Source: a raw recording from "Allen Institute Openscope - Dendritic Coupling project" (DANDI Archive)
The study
Awake head-fixed mice, free to run on a wheel, watch a screen while a two-photon mesoscope records two depths of a visual cortical area at once. The project asks whether coupling between apical dendrites and cell bodies depends on how well visual input matches predictions. Mice are habituated to Gabor-patch sequences and natural movies, whose patterns are violated in later sessions.

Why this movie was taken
It is one excerpt of many recordings, not chosen for what it shows, and may be uneventful. Female mouse 655042 (Cux2-CreERT2;Camk2a-tTA;Ai93, 100 days old), posteromedial visual area (PM). Layer 2/3 pyramidal neurons express GCaMP6f; brightening reports calcium rises with activity. Left: nominal 40 µm, aimed at apical dendrites (may include upper somata). Right: nominal 140 µm, aimed at cell bodies. Bright cells can ghost between panels at the same spot. Blank screen 0–9.8 s; then regular Gabor sequences, no violations, to 50.3 s (four 0.3 s images, 0.3 s blank, every 1.5 s). Recorded running speed is 0 throughout. Imaged at 9.5 Hz, 3 raw frames averaged (about 0.32 s per frame), motion-corrected and denoised by the authors; fixed contrast set separately per panel; shrunk. Scale not recorded; the picture may be rotated or mirrored.

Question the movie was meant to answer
Does calcium activity at each depth change between blank screen and Gabor sequences, where, and are the two depths related?

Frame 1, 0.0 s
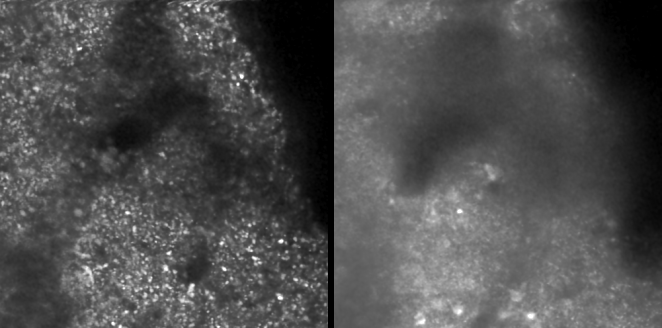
Layer 2/3 pyramidal neurons of visual area PM are being sampled at two levels of their own architecture. Their apical tufts spread through layer 1, where long-range and feedback axons contact them, while the cell bodies below integrate dendritic and more local feedforward input into spikes. GCaMP6f reports the calcium that enters through voltage-gated channels during spikes, and in dendrites also through NMDA receptors and local regenerative events. The experiment will ask whether the Gabor sequences, all regular here, recruit tufts and somata together or separately.

For now the screen is blank and the mouse is stationary, so any activity is spontaneous or a response to the uniform screen. The shallow plane is packed with fine puncta, probably dendrites cut in cross-section, with a few larger rounded profiles that may be upper somata. The deeper plane is mostly diffuse neuropil with a handful of bright spots, somata or thick processes. Two of these coincide with bright spots in the shallow plane, so they may be ghosts, or processes crossing both planes, rather than coupling. Dark bands across both planes are probably shadows of surface vessels; the signal-free margin may be a large vessel or the window edge. A single frame cannot separate active calcium from high baseline expression.

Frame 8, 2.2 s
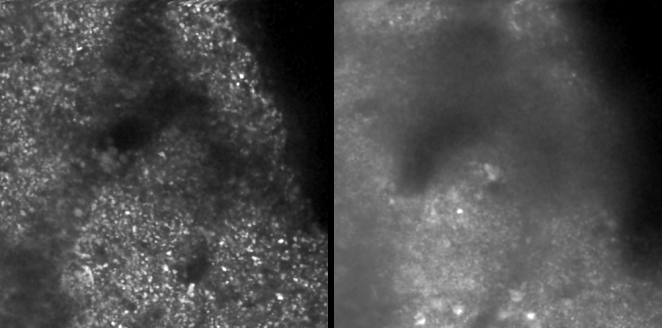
Under the blank screen, the layer 2/3 population stays quiet at both depths, with no soma or dendritic punctum showing a clear calcium transient. GCaMP6f signals from brief spike bursts typically rise within a frame or so here and fade over roughly a second, so a strong burst in a responsive cell should have stood out. Sparse firing is usual for these neurons, and single spikes are easily lost: in this same mouse cross, even high-resolution imaging caught only about 40% of them (PMC8060029).

The brightest profiles, including the deep ones that may be ghosts, look constant for 2.2 s, but their cores sit at the top of the display range, which would hide any further rise. They may be bright from strong expression, raised baseline calcium or sustained firing, and their steadiness cannot decide.

The deeper neuropil dims slightly, by about 2% in the open neuropil beside the vessel shadow and about 1% within it. Less summed activity in fine processes, a blood-volume change or a small focus change could each do this, so it is not evidence of a local response.

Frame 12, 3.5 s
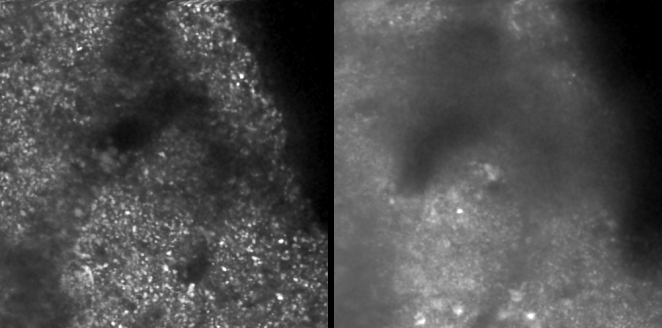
A local group of shallow processes, probably dendrites, raises its calcium while the rest of the layer 2/3 population stays quiet under the blank screen. In a patch beside the signal-free margin, several puncta brighten together at about 3.2–3.5 s, the strongest by roughly 15%, without shifting sideways. Their synchrony suggests branches of one or a few tufts sharing a signal, such as a back-propagating burst or a dendritic spike; neighbouring axons are less likely but possible. With no pattern on the screen and no running, the event is probably spontaneous.

The deeper plane brightens by about 3% in the same place at the same time, but smoothly and with no resolved soma. This may be deeper processes of the active cells, or light from the shallow event.

Elsewhere the deep plane shows some steady cell structure. A few faint profiles look like rings with darker centres, as expected when GCaMP6f fills the cytoplasm but is largely excluded from the nucleus. These are better candidates for cell bodies than the compact spot matching the shallow plane, although its core is too bright for the display to reveal a dark centre or a change.

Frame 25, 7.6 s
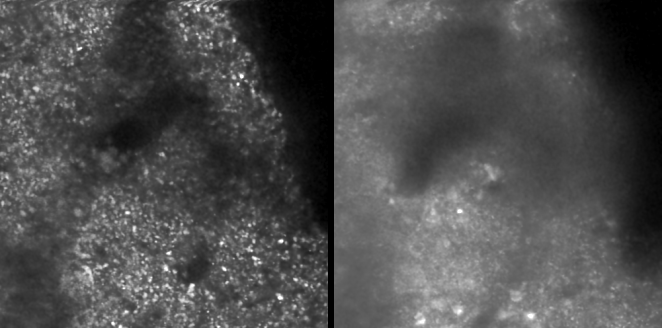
The shallow patch beside the signal-free margin loses its extra calcium quickly: most of the brightening seen at 3.5 s is gone within about 0.6 s, as expected for GCaMP6f after a brief burst. A second, weaker rise follows at about 6.0–6.6 s, still under the blank screen. It involves part of the same patch and also a neighbouring group of processes nearer the vessel shadow, then fades by about 7 s. Recurrence with partial overlap suggests that the same few tufts fire more than once, with different branches or cells contributing each time.

The deeper plane again brightens faintly, by about 1%, beneath the patch, while no ring-like, soma-like profile rises and decays. The irregular cluster beside a small dark gap keeps its shape and changes by only 1–2%, which fits strong expression or raised resting calcium. The brightest compact spots are at the top of the display range and cannot be judged.

Spontaneous events therefore already occur before the Gabor sequences, due at 9.8 s, and any later event must be compared with them.

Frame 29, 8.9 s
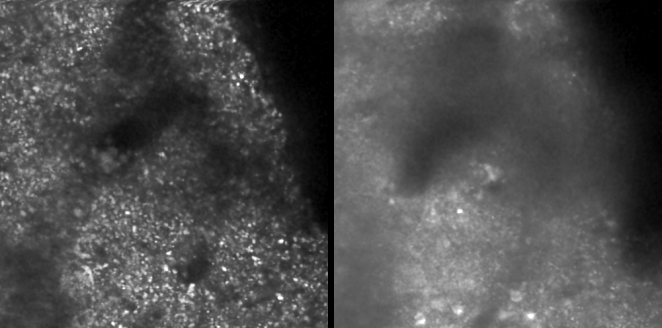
Layer 2/3 neurons show no new local event in the last stretch before the Gabor sequences, due about 0.9 s from now. No dendritic punctum in the shallow plane and no ring-like profile in the deeper plane rises and decays, and the patch that was active earlier holds its level.

The deeper neuropil brightens slightly, by about 2% on the open side of the vessel shadow and 1% in the other dense regions, but only about 0.6% within the shadow itself. The shallow plane stays constant to within about half a percent. A rise that is regional and confined to one depth fits summed activity in unresolved processes, which in other work is coherent across the cortical surface (PMC5519560). A slow change in blood volume or focus remains possible. The shadow's blurred edges stay in place, so vessel dilation or constriction is not evident, though a small diameter change would be hard to see.

Because this rise begins before any pattern appears, it cannot be a response to the Gabors.

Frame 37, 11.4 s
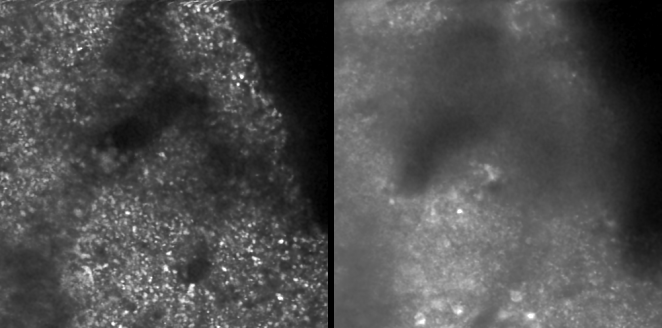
The first Gabor sequence has now played, from 9.8 s to about 11.3 s, and it has not recruited a visible population response at either depth. Through the onset and all four images, no dendritic punctum in the shallow plane and no ring-like profile in the deeper plane shows a clear rise and decay. The shallow patch that was active under the blank screen instead settles about 2% lower, a fall that one presentation cannot tie to the stimulus. The irregular deep cluster changes by less than 1%.

Input may still have reached PM. Layer 2/3 neurons respond sparsely, and a Gabor drives mainly cells whose receptive field and tuning match it. Habituation to these sequences and the lower visual gain known in stationary mice could weaken responses further, though neither is tested here. One or a few spikes per cell could also be lost in averaging and denoising.

The deeper neuropil slips back by about 0.5–2%, a change no larger than those before onset, so it cannot be read as a stimulus response. One presentation is too little to call these cells unresponsive.

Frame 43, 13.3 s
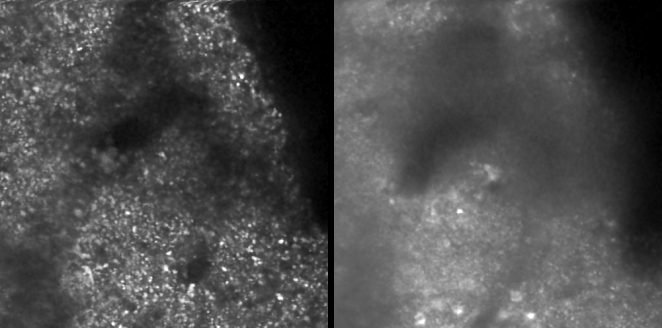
Layer 2/3 neurons in PM show no transient through the second Gabor sequence, its closing blank at about 12.5 s, and the start of the third. No dendritic punctum in the shallow plane brightens and decays with the images, including the cluster of rounded, possibly somatic profiles beside the dark vessel band. The ring-like profiles and irregular cluster in the deeper plane are just as quiet, with no visible response to the blank.

A few shallow puncta do change, but slowly. One at the signal-free margin is now more than half again as bright as at the start, while others away from it have faded. Opposite changes over many seconds fit fine processes drifting slightly into or out of focus better than calcium transients.

Repetition makes a strong response shared by many cells less likely, since it would have had a second chance to appear. Because GCaMP6f decays over a time comparable to or longer than each 0.3 s image, sustained drive should build into a plateau, and none is visible. Weak, sparse spiking could still follow the sequence, but detecting it would require averaging each cell over many repeats.

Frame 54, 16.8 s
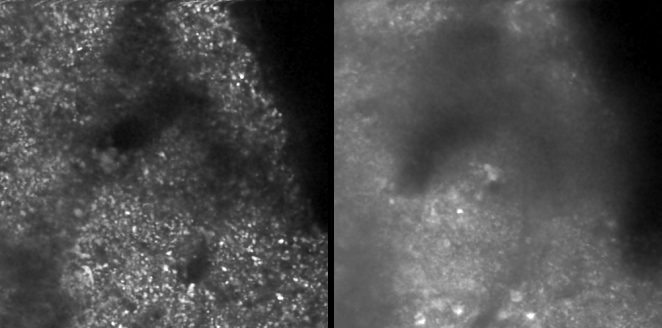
Layer 2/3 neurons show no transient through the rest of the third Gabor sequence, the whole fourth and most of the fifth. No ring-like profile in the deeper plane rises and decays, and the irregular cluster changes only with its surroundings, by about 1%. The deeper neuropil sinks by about 1.5% in the open tissue beside the vessel shadow and by about 0.5% within it, with no step at sequence boundaries.

The tufts give a complementary test. In other work on layer 5 neurons, most tuft calcium transients are widespread and highly correlated between branches of one cell (PMC6974354), so an event here should light up several puncta together. The patch beside the signal-free margin did so under the blank screen, yet during these sequences neither it nor any other group brightens. The Gabors therefore do not reliably drive even the processes known to be active in this field, though weak events remain possible. Adaptation to repetition cannot be inferred either, because even the first sequence evoked no visible response that could then have declined.

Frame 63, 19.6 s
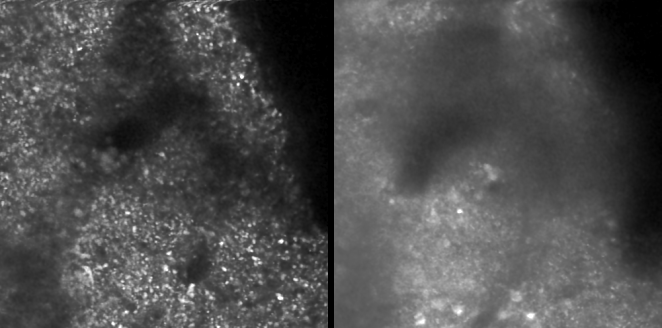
Layer 2/3 neurons in PM show no clear transient through the end of the fifth Gabor sequence, the whole sixth and about half of the seventh. No ring-like profile in the deeper plane and no dendritic punctum or rounded profile in the shallow plane shows a clear rise and decay. The irregular deep cluster keeps its shape and fades by about 3%, gradually, across the sequence boundaries at about 17.3 and 18.8 s.

The neuropil gives a further check, because it pools calcium from many fine processes that cannot be resolved singly. Broad synchronous drive should raise it most where labelled tissue is dense. Instead, the deeper neuropil dims by about 1–2%, and the vessel shadow by about 0.6%, without following the sequences. The unequal fall argues against a simple change in detected light; less background activity, blood-volume change or slow focus drift could each contribute. Weak or asynchronous firing could still be hidden.

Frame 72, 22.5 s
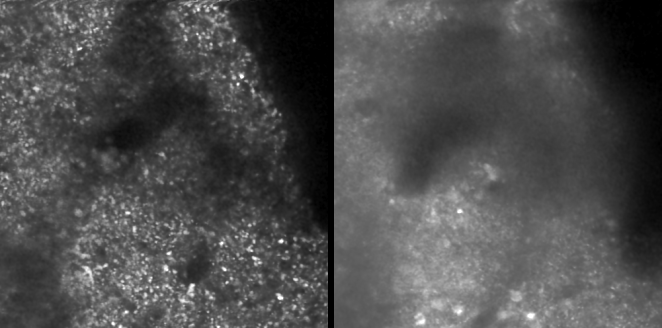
Layer 2/3 neurons in PM stay near resting calcium through the end of the seventh Gabor sequence, the whole eighth and about half of the ninth. No deep soma-like profile or shallow punctum rises and decays with them, and the slight diffuse flicker around the vessel shadow does not follow the sequences.

One rounded profile in the deeper plane, below the compact bright spot, looks evenly filled rather than ring-like. It may be a soma cut above or below its nucleus, or one with indicator inside the nucleus, which in other work can accompany overexpression and altered calcium signals. Its steady, modest brightness cannot decide between these.

Some Ai93 crosses, in other work, show brief, cortex-wide epileptiform events. These should light up much of the neuropil at both depths, and nothing like that appears here. Weak, sparse firing remains possible, and there is still no event with which to relate the two depths.

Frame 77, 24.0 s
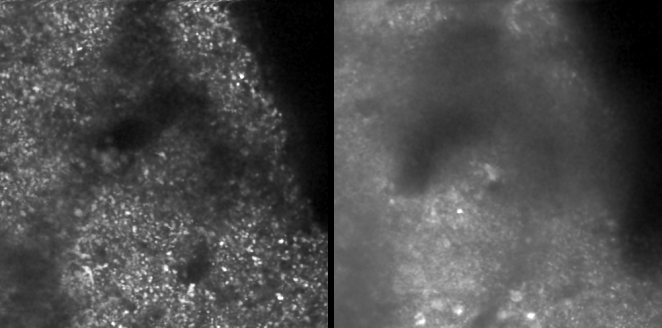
A patch of shallow processes beside the signal-free margin, the same tissue that was active under the blank screen, raises its calcium at the end of this interval. It begins to brighten at about 23.7 s and by 24.0 s some 16 of about 50 puncta there are more than 10% above their level. Such synchrony suggests branches of one or a few tufts sharing a back-propagating burst or a dendritic spike. The puncta brighten in place while their surroundings do not darken, so tissue movement is unlikely to explain it.

The rise falls within the third image of the tenth Gabor sequence, but the previous sequences passed without one, so it is not a reliable response to that image. It may be spontaneous.

The deeper plane brightens by about 4% in the same place, as a smooth haze with no resolved soma, so the depths change together here. Active processes at depth or light from the shallow event could both produce that. Elsewhere, no ring-like profile and no other group of puncta shows a clear rise and decay through the end of the ninth sequence and its blank at about 23.0 s.

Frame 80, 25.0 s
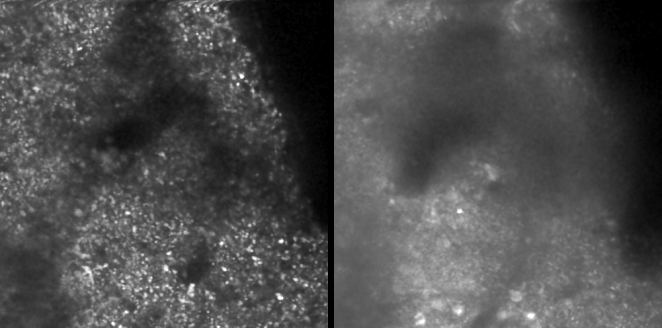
The shallow patch reaches its calcium peak at about 24.3 s, during the fourth image of the tenth Gabor sequence, and falls back within about 0.3 s. At the peak about 22 of 50 puncta are more than 10% brighter, the strongest by about 40%, and a neighbouring group nearer the vessel shadow joins in. The rapid rise and fall fit a brief burst or dendritic spike reported by GCaMP6f. Spread to a second group suggests either more branches of the same tufts or another cell recruited with them. The other shallow puncta keep their brightness, so recruitment is strictly local.

The deeper plane rises with it, by about 4–8% beneath the patch, smoothly and without copying the fine pattern of puncta. This fits blurred deeper processes or scattered light, but not a sharp ghost. No deep ring-like profile follows. Afterwards the deep neuropil dims by about 1–2.5% across the field, including the vessel shadow.

In predictive-processing models, familiar input leaves little error signal for superficial neurons to carry. One event in ten identical sequences neither supports nor contradicts that, and no violation is shown for comparison.

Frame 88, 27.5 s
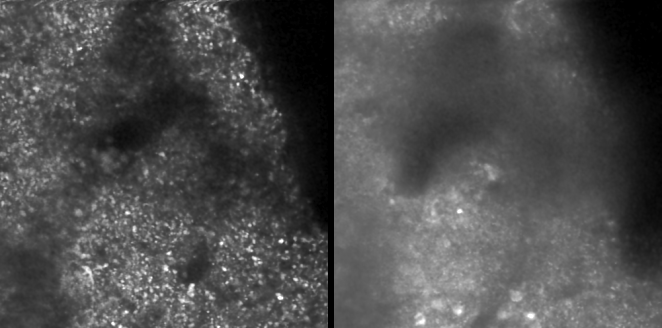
Layer 2/3 neurons in PM return to a quiet state for most of this interval, through the eleventh Gabor sequence, its blank at about 26.0 s and the images of the twelfth. At its end, at about 27.5 s, the shallow patch beside the signal-free margin begins to brighten again by a few percent. The ring-like profiles in the deeper plane show no rise and decay. The deep neuropil dips further at about 25.3 s, then regains about 1–2% by 27.5 s, while the vessel shadow regains only about 0.2%, so the recovery belongs mainly to labelled tissue.

Blood vessels offer an indirect check. In other work, strong local activity dilates arterioles within a second or two, and the added blood absorbs more light. After about 18 s of sequences, the vessel shadows show no progressive widening or darkening at either depth. This fits weak overall drive, with activity confined to small groups of processes, though the blurred edges could hide small dilations and the vessel type is unknown.

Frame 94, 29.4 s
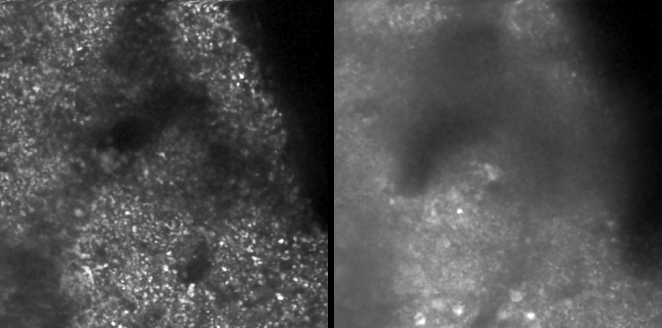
The shallow patch beside the signal-free margin produces another brief calcium rise, peaking at about 27.8 s and gone by about 28.5 s. Fewer puncta take part than at 24.3 s: about six exceed 10%, the strongest by about 23%. Partial recruitment of the same tissue suggests that different branches, or different cells, join from one event to the next. The rise had begun before the thirteenth Gabor sequence started at about 27.8 s, so that sequence's first image did not trigger it. It also falls at another phase of the cycle than the previous event, which argues against stimulus locking.

The deeper plane again brightens by about 2.5% beneath the patch, smoothly and with no resolved soma. No ring-like profile shows a transient.

The irregular deep cluster has a short, faint extension beside its brightest part. It could be a soma with a proximal dendrite, or several overlapping processes. It brightens by about 2% over the interval together with the surrounding neuropil, not as a burst of its own. A strong, reliable response in the resolved cells is now unlikely, though rare responders and single spikes remain possible.

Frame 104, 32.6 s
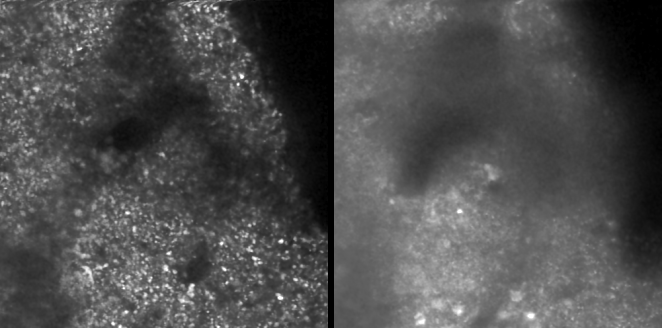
Layer 2/3 neurons in PM show little local activity through the rest of the fourteenth Gabor sequence, the whole fifteenth and the first image of the sixteenth. One punctum in the recurrently active patch rises by about 10% between about 29.7 and 30.4 s, but its neighbours do not clearly follow, so this may be a weak event in a single branch. No deep ring-like profile rises and decays with the images or with the blanks at about 30.5 and 32.0 s. The deep neuropil reaches a broad peak at about 30.4 s and then subsides by 1–2%, too slowly to follow single images.

A few longer processes offer a view the puncta cannot. In the shallow plane, a bright profile with several short arms, beside a dark shadow, may be a dendritic branch point lying in the plane. In the deeper plane, a short oblique streak is probably a dendrite or axon segment. A dendritic spike or back-propagating burst should raise calcium along a stretch of such a process, yet neither shows a transient. Small events confined to single spines would probably be too small to resolve here.

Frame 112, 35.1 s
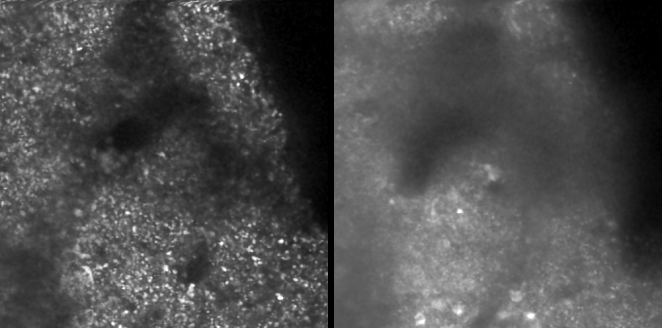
Layer 2/3 neurons in PM show no transient through the rest of the sixteenth Gabor sequence, its blank at about 33.5 s, and all four images of the seventeenth. No deep ring-like profile or shallow punctum rises and decays, and the patch beside the signal-free margin is at a low ebb. The deep plane dims by about 1–2% everywhere, the vessel shadow and the irregular cluster included, and the shallow plane by about 0.6%. A change this uniform favours a shared optical cause over any one group of cells.

This silence does not show that the sequences leave the circuit untouched. Inhibitory interneurons, which this Cux2-based labelling should largely miss, could be active: in other work, somatostatin cells inhibit distal dendrites and parvalbumin cells restrain somatic spiking. If most pyramidal cells are already near their calcium floor, GCaMP6f would barely dim under added inhibition. Suppression and simple lack of drive therefore look alike here, and the recurrent patch, being active only now and then, gives too few events to show whether inhibition shuts it down.

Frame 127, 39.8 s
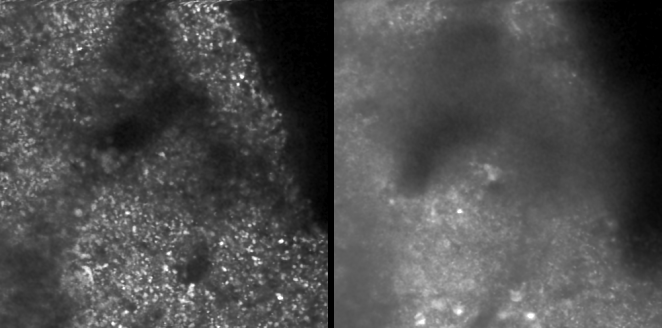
Layer 2/3 neurons in PM show no strong transient through the blank closing the seventeenth Gabor sequence, three more full sequences, and the start of the twenty-first at about 39.8 s. No deep ring-like profile shows a clear rise and decay. The recurrently active shallow patch brightens as a whole by about 6%, but gradually over several seconds and without steps at sequence onsets.

Slow change is also clear elsewhere in the shallow plane. Since the start, a few puncta have become about 40–50% brighter and others almost 30% dimmer, including some along the signal-free margin. Because the changes run in both directions over tens of seconds, thin processes drifting through the focal plane are more likely than calcium building up. The dense neuropil as a whole has not climbed to a sustained higher level after about 30 s of sequences. Neurons normally hold calcium low with membrane pumps, sodium–calcium exchange and uptake into the endoplasmic reticulum, which probably keep pace with whatever input arrives here. The slow rise of the patch could be focus drift, frequent weak events or both.

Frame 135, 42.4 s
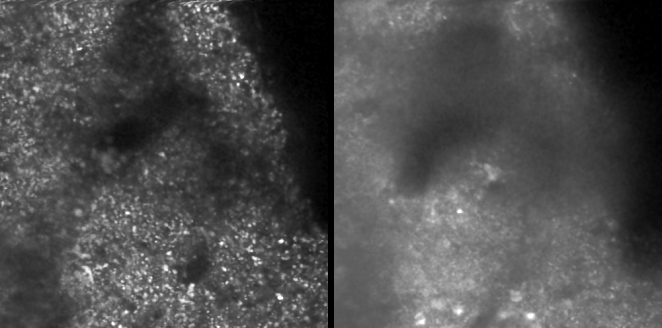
Layer 2/3 neurons in PM stay mostly quiet through the twenty-first Gabor sequence, its blank at about 41.0 s, and into the fourth image of the twenty-second. No deep ring-like profile shows a clear rise and decay. In the recurrently active shallow patch, one punctum starts to brighten, by about 10%, at about 42.4 s. The deep neuropil and the irregular cluster brighten together by about 1–3%, more than the vessel shadow at under 1%, so this is a regional change in labelled tissue rather than a transient of that cell.

The two depths do not test silence equally well. Shallow puncta stand out sharply, so a dendritic transient there is easier to see. Deep cells sit in a hazy background, probably partly out-of-focus fluorescence, which would dilute a weak somatic rise. Neurons beneath the vessel shadow are barely resolved, so their quiet appearance says little about their firing. The earlier shallow events had only a smooth glow beneath them and no resolved soma, and this limit means that the missing somatic partner does not by itself prove decoupling.

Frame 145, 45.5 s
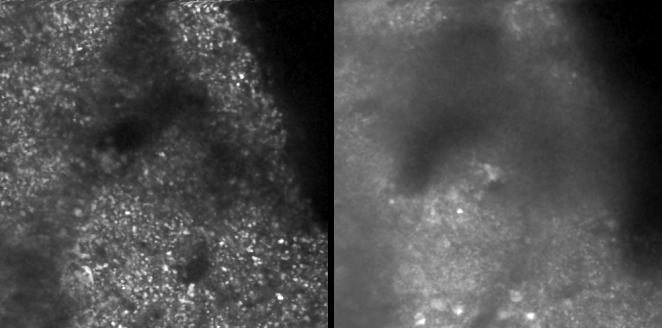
The shallow patch beside the signal-free margin fires again: several puncta rise together at about 42.7–43.0 s, the strongest by about 24%, and most of the increase is gone by 43.3 s. The event spans the blank closing the twenty-second Gabor sequence, from about 42.5 s, and the first image of the twenty-third. The earlier events fell in a late image and around a sequence onset, so there is no consistent phase, and spontaneous activity in a few tufts is the simplest reading. Many of the same puncta take part as in the strongest earlier event, as expected if one set of branches recurs.

The deeper plane brightens by about 3% beneath the patch at the same time, again without a resolved soma. No other group of puncta rises and decays through the twenty-third and twenty-fourth sequences.

These events provide an internal positive control: GCaMP6f can report transients in these processes. They do not show that the bright deep profiles respond equally well, because high expression buffers calcium, raised baseline leaves little room to brighten, and the brightest cores exceed the display range.

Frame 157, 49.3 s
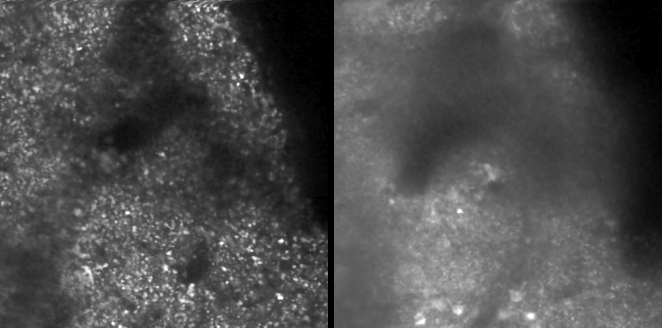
The recurrent shallow patch shows one more calcium event in this interval, at about 46.2–47.1 s, during the twenty-fifth Gabor sequence. Several puncta rise by 10–18% at about 46.5 s. One of them stays high for longer, about 25% up at 47.1 s when its neighbours have nearly recovered, which suggests a separate branch or cell with its own activity. The patch is back down by about 48 s, and no further transient follows through the twenty-sixth sequence and into the second image of the twenty-seventh, the last one. The deep plane glows faintly beneath the patch during the event, by about 2%, but no ring-like profile follows. The irregular deep cluster ends about 1.5% dimmer together with its surroundings, so this is not a fall in that cell alone.

Area preference may help explain why other cells stay quiet: in other work, mouse PM neurons favour fine patterns and slow changes (PMC9170684), so brief Gabors replaced every 0.3 s could drive them poorly. The Gabors' spatial detail is not given here, so this is a guess.

Similar brief events occurred under the blank screen, so the sequences do not introduce a new kind of activity.

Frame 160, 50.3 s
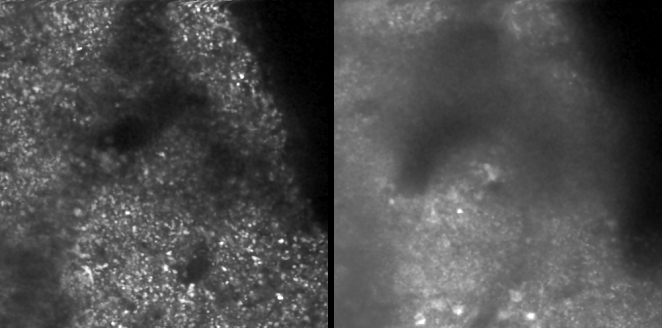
Layer 2/3 neurons in PM end the movie without a further transient, through the last images of the twenty-seventh Gabor sequence and its closing blank from about 50.0 s. No shallow punctum or deep ring-like profile rises and decays, and no visible response follows the images' disappearance. The irregular deep cluster dims by only about half a percent, as does the neuropil around it.

One shallow patch beside the signal-free margin was the exception to an otherwise quiet field. It brightened briefly at about 3.5 and 6.5 s under the blank screen and at about 24, 28, 43 and 46.5 s during the sequences, each time with a smoother rise beneath it in the deeper plane. Two events in 9.8 s and four in 40.5 s are too few to claim a change in rate, and they fall at different phases of the 1.5 s cycle. Neither depth shows a rhythm at that cycle stronger than at neighbouring periods, so locked responses shared across the field are weak or absent. Sparse tuning, a stationary animal, habituation and weak indicator responses all remain possible reasons. Cell-by-cell averaging could still reveal rare locked responders.

